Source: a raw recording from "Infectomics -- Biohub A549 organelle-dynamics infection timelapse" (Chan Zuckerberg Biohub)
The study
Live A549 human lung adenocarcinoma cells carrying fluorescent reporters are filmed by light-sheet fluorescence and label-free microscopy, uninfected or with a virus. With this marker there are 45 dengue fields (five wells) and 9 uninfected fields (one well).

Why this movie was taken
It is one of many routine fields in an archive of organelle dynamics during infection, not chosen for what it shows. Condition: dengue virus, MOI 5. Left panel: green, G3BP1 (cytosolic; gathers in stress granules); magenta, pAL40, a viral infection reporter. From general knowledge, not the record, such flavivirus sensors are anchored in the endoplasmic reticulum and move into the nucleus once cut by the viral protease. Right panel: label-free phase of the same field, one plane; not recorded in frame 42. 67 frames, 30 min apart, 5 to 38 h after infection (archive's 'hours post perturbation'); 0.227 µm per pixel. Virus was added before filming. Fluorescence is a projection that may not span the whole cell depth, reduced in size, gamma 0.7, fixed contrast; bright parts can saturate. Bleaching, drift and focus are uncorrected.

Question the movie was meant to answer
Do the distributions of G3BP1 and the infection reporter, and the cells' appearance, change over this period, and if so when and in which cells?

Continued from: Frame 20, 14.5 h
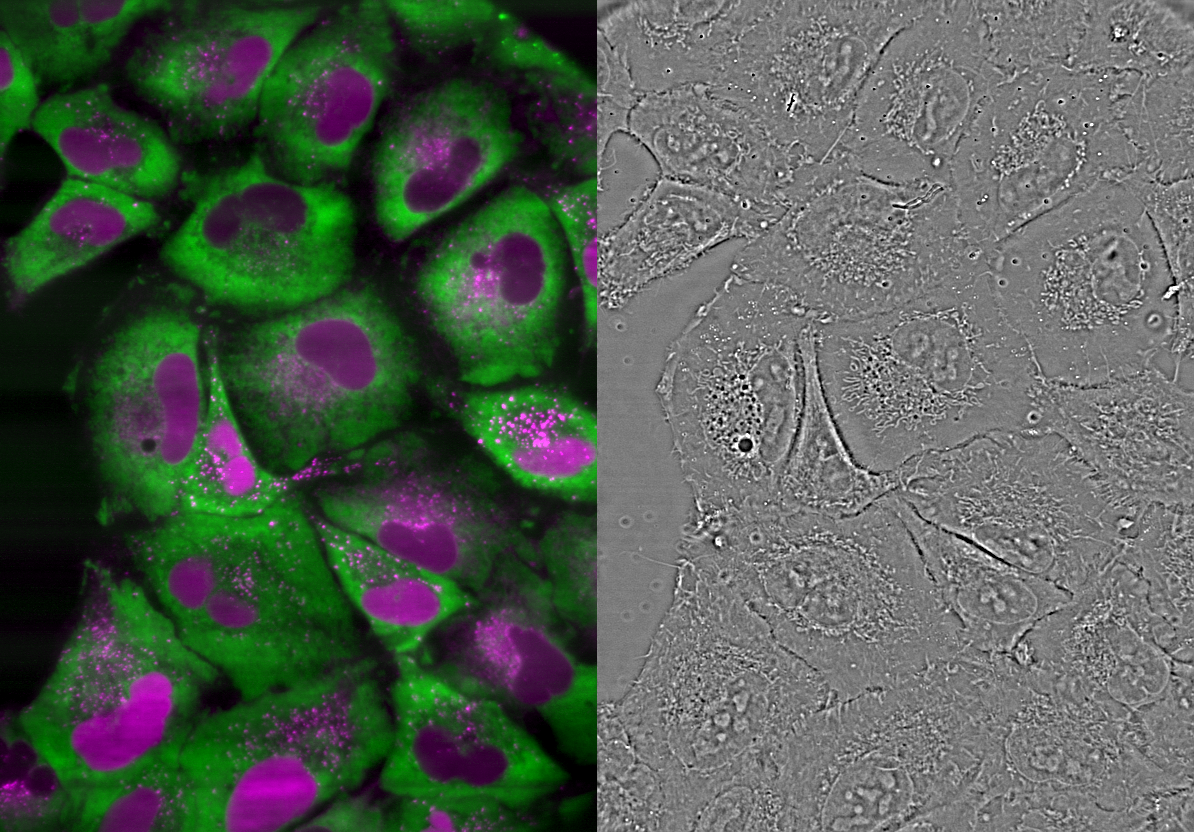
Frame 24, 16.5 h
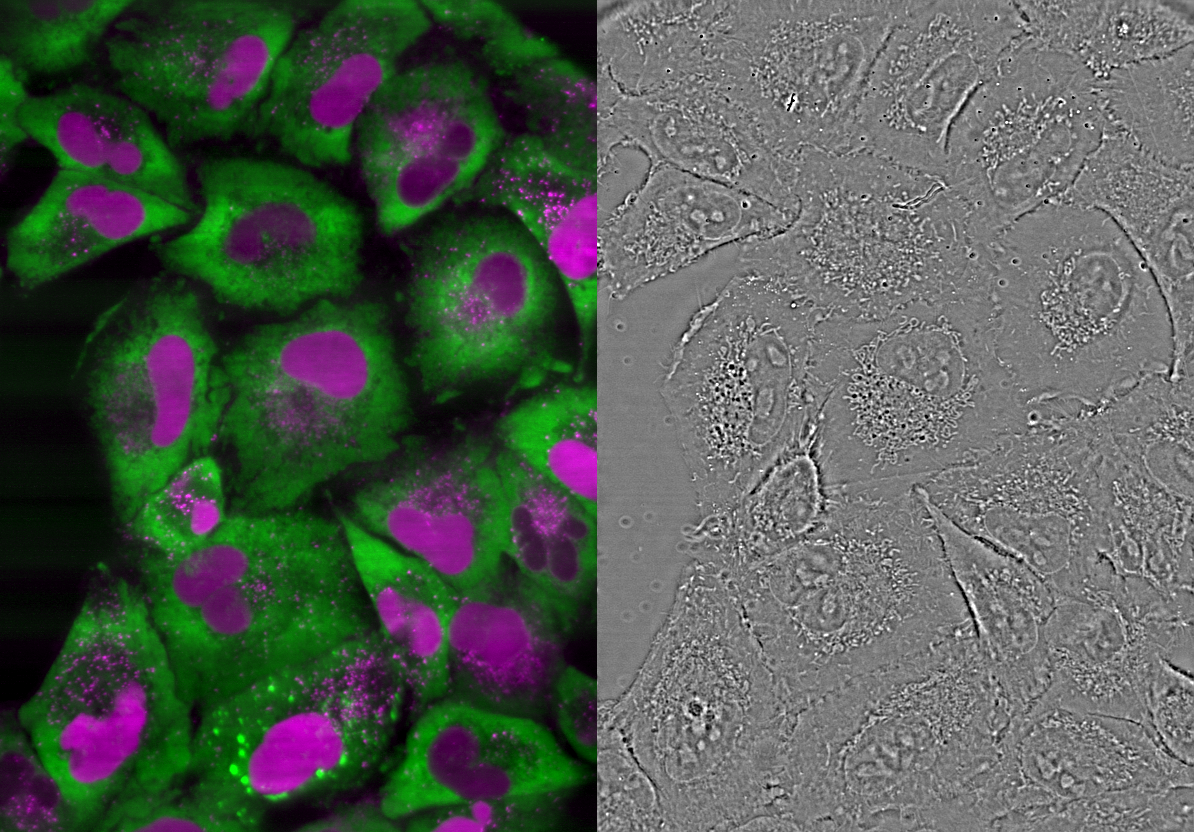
G3BP1 stress granules form in a second cell, the broad one at the lower edge, whose nucleus is among the richest in reporter; this onset is in full view. Its G3BP1 is still smooth at 15.5 h; by 16.0 h scattered foci appear, and by 16.5 h larger ones lie around the nucleus while the diffuse pool thins, fitting condensation of existing protein. Translation has probably stalled here as well, perhaps through PKR, which in other work phosphorylates eIF2α on sensing double-stranded RNA [PMC4996823], though other stresses are possible. Equally bright nuclei nearby lack granules, so nuclear reporter alone does not predict this response.

Nuclear reporter rises more widely, notably in the large central cell, the left cell and two cells at right, while a few nuclei stay dim. Uninfected nuclei remain dim over the same hours, so this fits protease activity starting cell by cell rather than a general leak.

A rounded cell at the right edge at 15.0 h is probably the source of a cell with a multilobed, reporter-poor nucleus, suggesting mitosis reset it. The small puncta-rich cell loses its long process and contracts.

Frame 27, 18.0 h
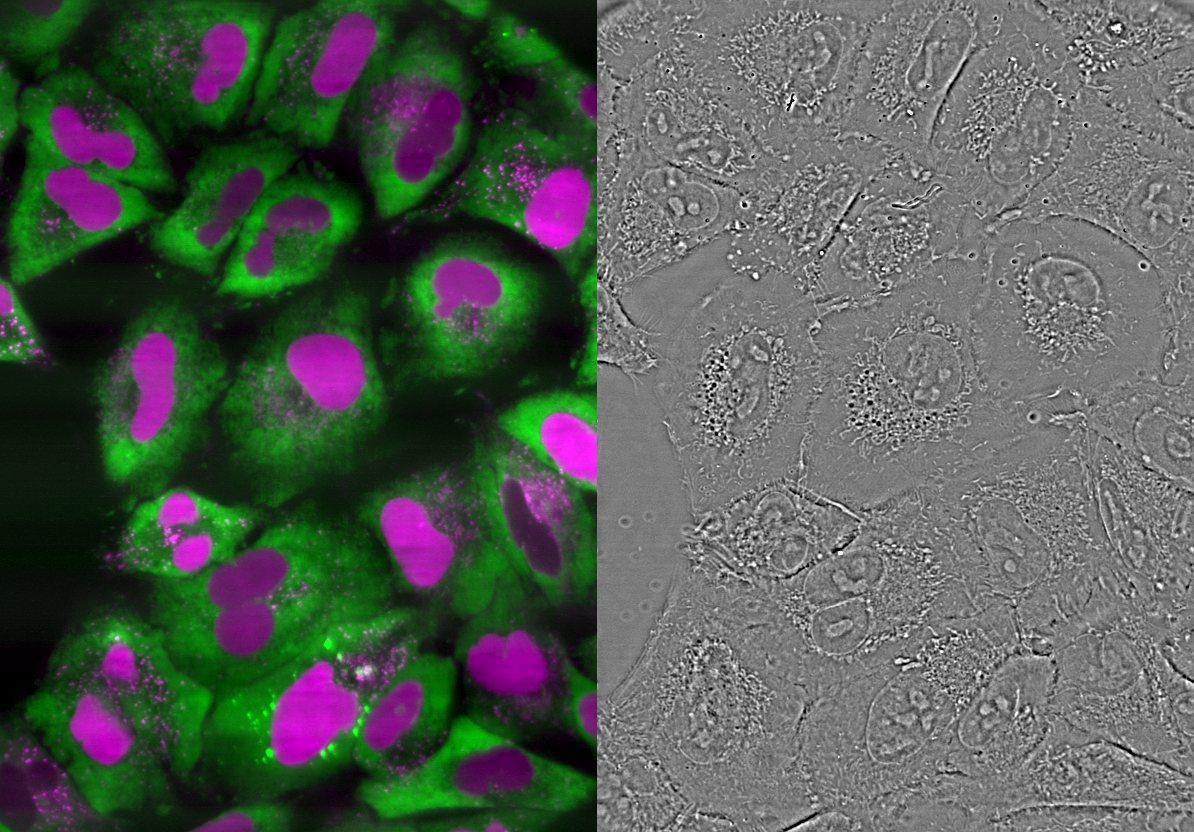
The granules of the broad lower-edge cell are the only ones now in view, and they are being remodelled. Its largest G3BP1 foci persist through 17.5 h, crowded beside the nucleus, and by 18.0 h they are smaller but no more numerous. The diffuse pool there looks stronger, so some G3BP1 is probably dissolving back into the cytoplasm, though a changed focal depth could contribute.

Nuclear reporter keeps rising in selected cells, including the large central one, its right-hand neighbour and the small puncta-rich cell, whose two nuclei are now distinct as it respreads. In the central nucleus it has climbed about sixfold in five hours. Spreading protease activity remains the likely reading.

One reporter-poor cell still divides: it rounds at 17.0 h around a G3BP1-free bar, probably a metaphase plate, and two daughters have flattened by 18.0 h. Their nuclei already hold about as much reporter as the mother's, so my mitotic-reset explanation for the multilobed cell is weakened. That nucleus, now one elongated body, stays poor in reporter, perhaps because infection is absent or late.

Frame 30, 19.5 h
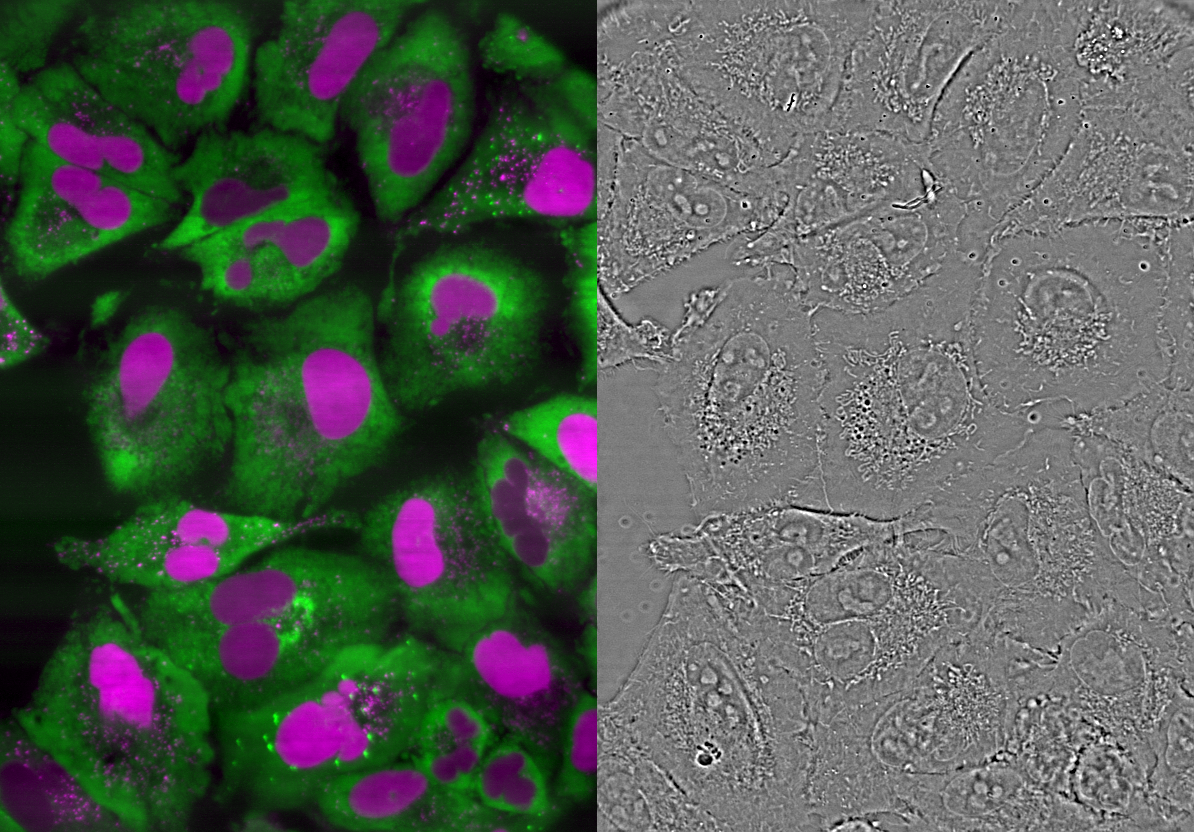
Two more cells now condense G3BP1, in different forms. In the puncta-rich cell at the upper right, whose nucleus is strongly reporter-positive, G3BP1 is smooth at 19.0 h and discrete granules stud the cytoplasm by 19.5 h, an abrupt onset that fits translation arrest. In the binucleate cell below centre, small foci scatter through the cytoplasm at 18.5 h, then a ribbon-like patch beside the two nuclei strengthens through 19.5 h. This may be stress granules gathered near the centrosome, or G3BP1 accumulating at perinuclear membranes where dengue could be replicating; its shape is unlike discrete granules. Its nuclei hold only moderate reporter, so G3BP1 condensation does not simply track nuclear reporter.

The broad lower-edge cell keeps granules, but they become smaller. Its nucleus bulges from 18.5 h and is multilobed by 19.5 h, toward its puncta-rich juxtanuclear zone, perhaps because organelles or cytoskeleton deform the envelope. The reporter remains concentrated inside, so the envelope has not grossly failed.

Division also continues at lower right: a cell rounds around a faint bar at 18.5 h, gives a blebbing pair at 19.0 h, and two lobed, reporter-containing nuclei by 19.5 h. The small puncta-rich cell elongates again.

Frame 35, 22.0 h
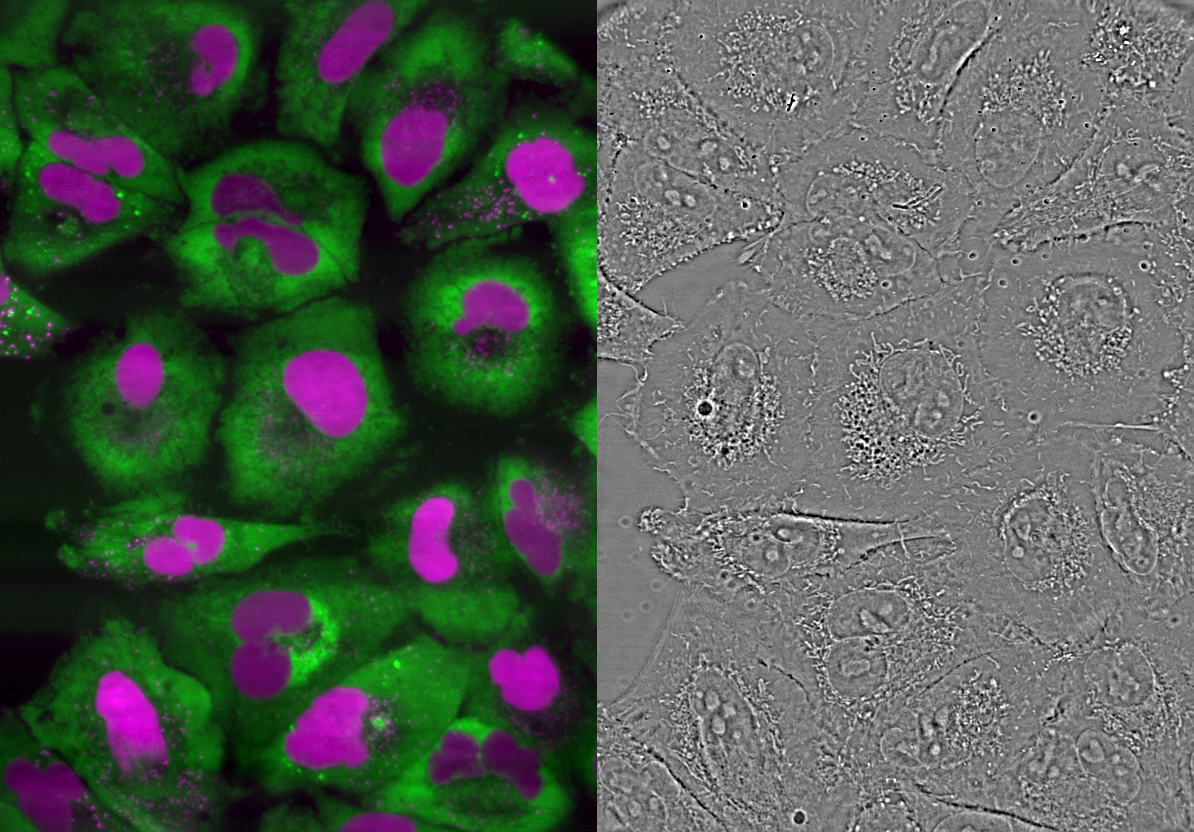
The broad lower-edge cell is recovering from its stress response. Its G3BP1 granules dwindle from many at 19.5 h to a few by 21.5 h while the diffuse pool strengthens, so the protein is probably dissolving back as translation resumes. Its nuclear bulges also withdraw, arguing against irreversible envelope damage. The upper-right puncta-rich cell follows a similar course: the granules that appeared at 19.5 h gather near the nucleus and thin out by 22.0 h.

In contrast, the binucleate cell keeps its G3BP1 patch, which becomes a crescent around the puncta-rich zone beside its nuclei. This persistence slightly favours recruitment to a perinuclear compartment, perhaps replication membranes, although clustered granules remain possible. A small juxtanuclear patch appears in the broad lower-edge cell at 22.0 h, possibly the same kind of structure.

Small G3BP1 foci also emerge in a puncta-rich cell cut by the left edge by 21.5 h and in the lower of the upper-left daughters by 22.0 h, so condensation may be spreading.

Nuclear reporter rises in the cell beside the upper-right puncta-rich one, and modestly in the multilobed cell, whose low level was therefore temporary. The latest lower-right daughters flatten, but no boundary between them is clear.

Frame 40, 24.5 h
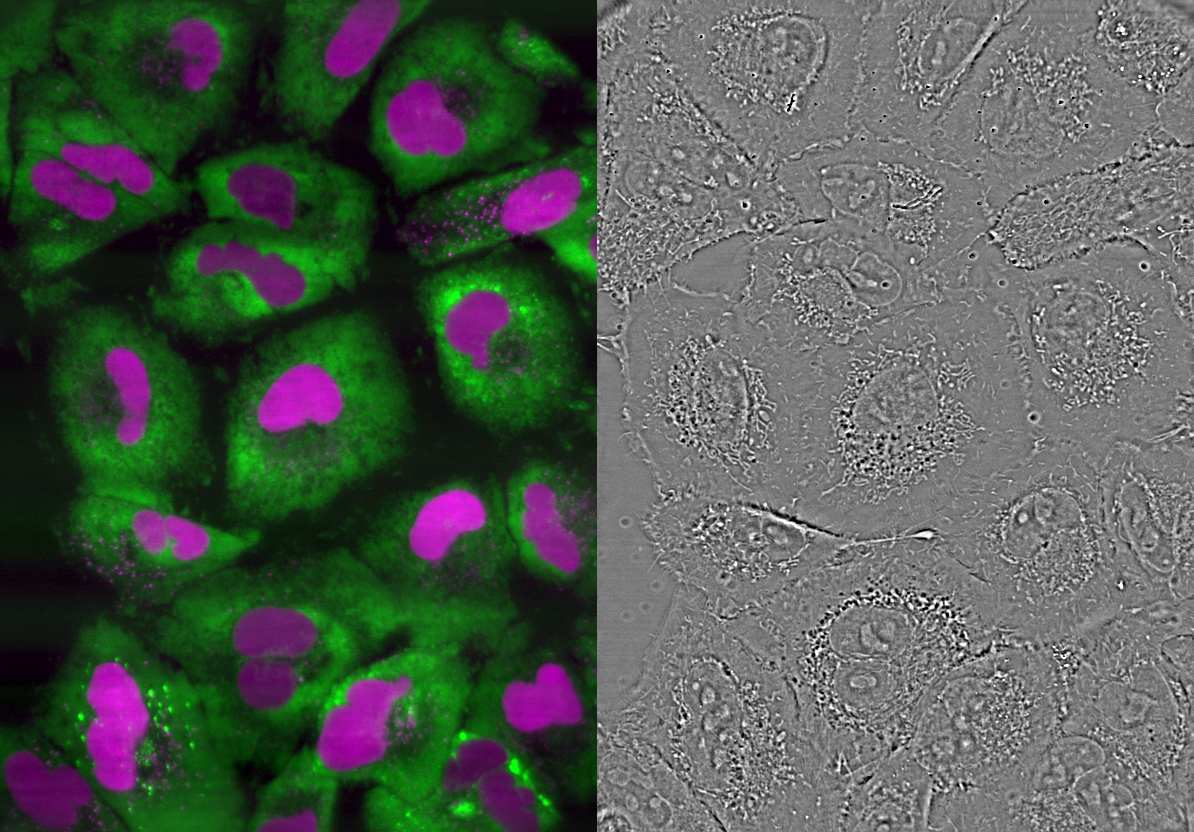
G3BP1 condensation is now spreading as brief, unsynchronised episodes, as if cells repeatedly enter and leave translation arrest. The rounded cell at left, smooth at 22.0 h, fills with fine foci by 22.5 h. They become fewer and larger by 23.0 h, probably by fusion, and are nearly gone by 24.0 h. The lower-left cell, with a strongly reporter-positive nucleus, forms granules at 22.5 h and still has many at 24.5 h. The latest lower-right daughters follow at 23.0 h despite dimmer nuclei, so reporter level again fails to predict the response. The rounded cell at right begins to show perinuclear foci by 24.5 h.

The binucleate cell's G3BP1 crescent fades to nearly nothing by 24.5 h, while dark-rimmed vesicles or organelles ring its nuclei in phase. This weakens my idea of stable recruitment to replication membranes; a reversible condensate or organelle rearrangement fits too.

The upper-left daughter's foci also disappear. Most nuclei retain reporter, without a clear new rise, and no cell visibly dies.

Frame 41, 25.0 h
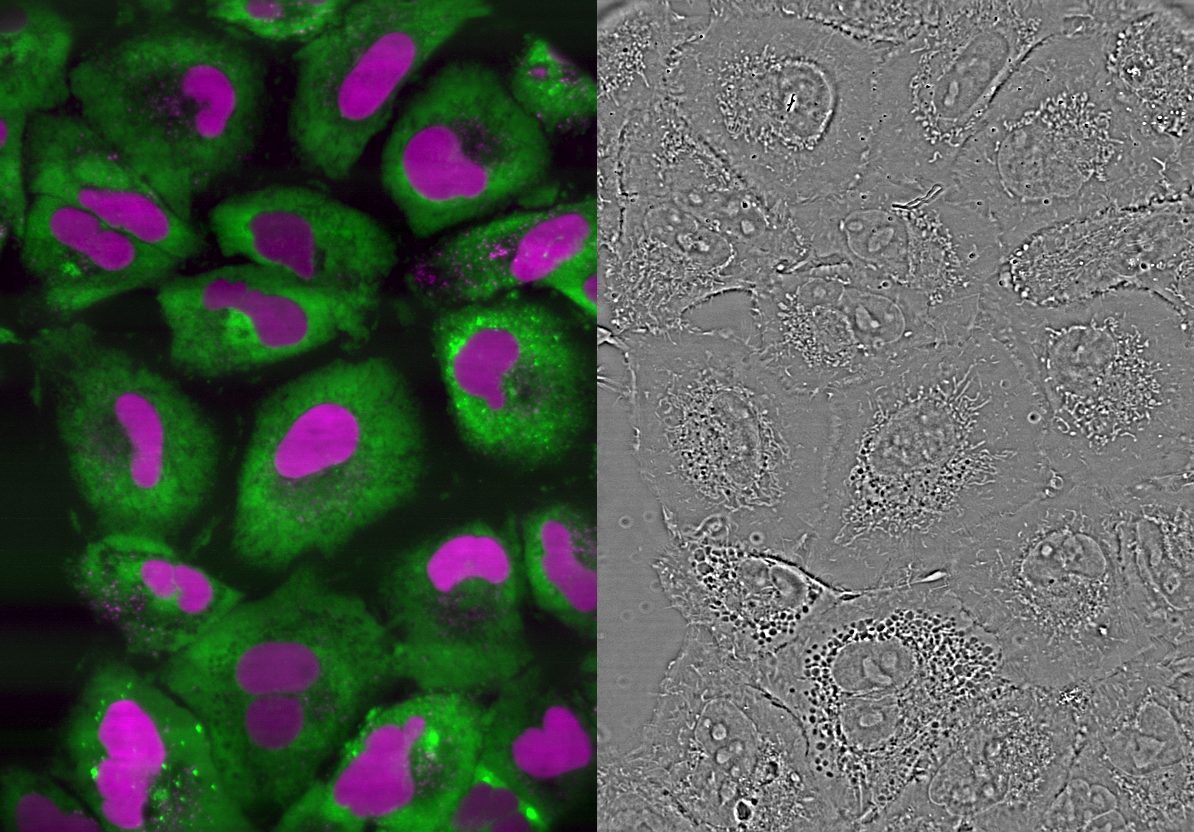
Two cells are now filling with rounded vesicles, a cytoplasmic change distinct from the G3BP1 response. In the binucleate cell, the dark-rimmed bodies ringing the nuclei at 24.5 h become larger and far more numerous, while the small puncta-rich cell acquires a similar ring. Threadlike organelles persist in neighbours, and uninfected cells show no such vesicles at this time, so neither a focus shift nor the slight repositioning of the field explains them. They could be vacuoles, swollen mitochondria or lipid droplets; dengue is known to remodel lipid stores, but nothing here identifies them. G3BP1 stays mostly diffuse in the binucleate cell, so the vesicles do not require ongoing visible condensation.

Granules keep cycling elsewhere. In the rounded cell at right, fine foci now spread through much of the cytoplasm. The upper-right puncta-rich cell, whose first granules had thinned out by about 22.5 h, is again filled with fine foci, which began to return around 24.0 h: a second episode in the same cell, and probably renewed translation arrest. The lower-left cell has fewer granules, suggesting dissolution or fusion. The broad lower-edge cell's juxtanuclear G3BP1 patch strengthens, so its recovery was not final. Nuclear reporter is essentially unchanged.

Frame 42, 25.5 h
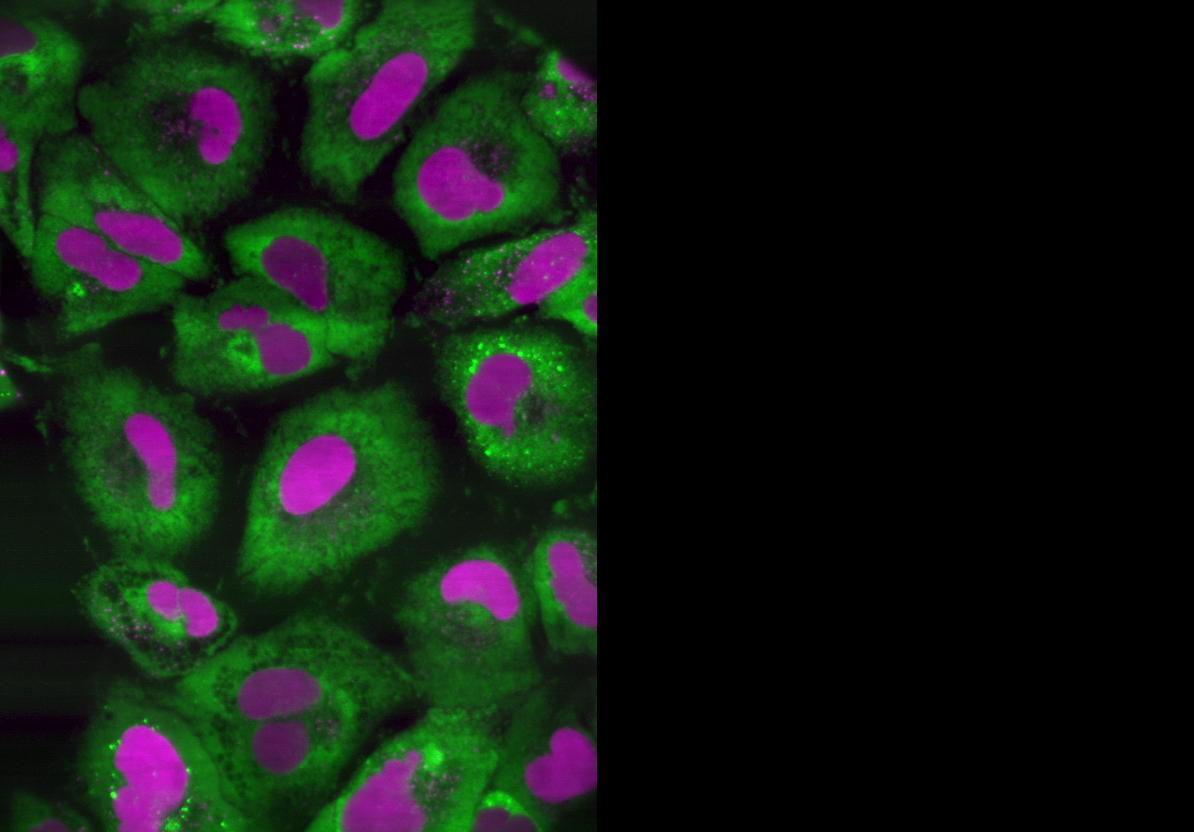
The rounded cell at right is consolidating its stress granules: many of the fine G3BP1 foci seen at 25.0 h give way to fewer, larger ones, especially beside the nucleus and toward the upper edge. Fusion or growth of some condensates at the expense of others would explain this, and it repeats the fine-to-coarse sequence seen in the rounded cell at left. Its translation is probably still arrested. Foci persist in the upper-right puncta-rich cell, while the lower-left cell keeps mainly small granules along its nucleus. The first responder retains its juxtanuclear patch and now shows scattered fine foci, perhaps a second round of condensation.

In the small puncta-rich cell, G3BP1 is now broken up by many dark gaps, and smaller gaps mark the binucleate cell. These are probably the rounded vesicles excluding cytosol, though phase is missing here and cannot confirm it. Their contents remain unidentified. Nuclear reporter shows no clear change.

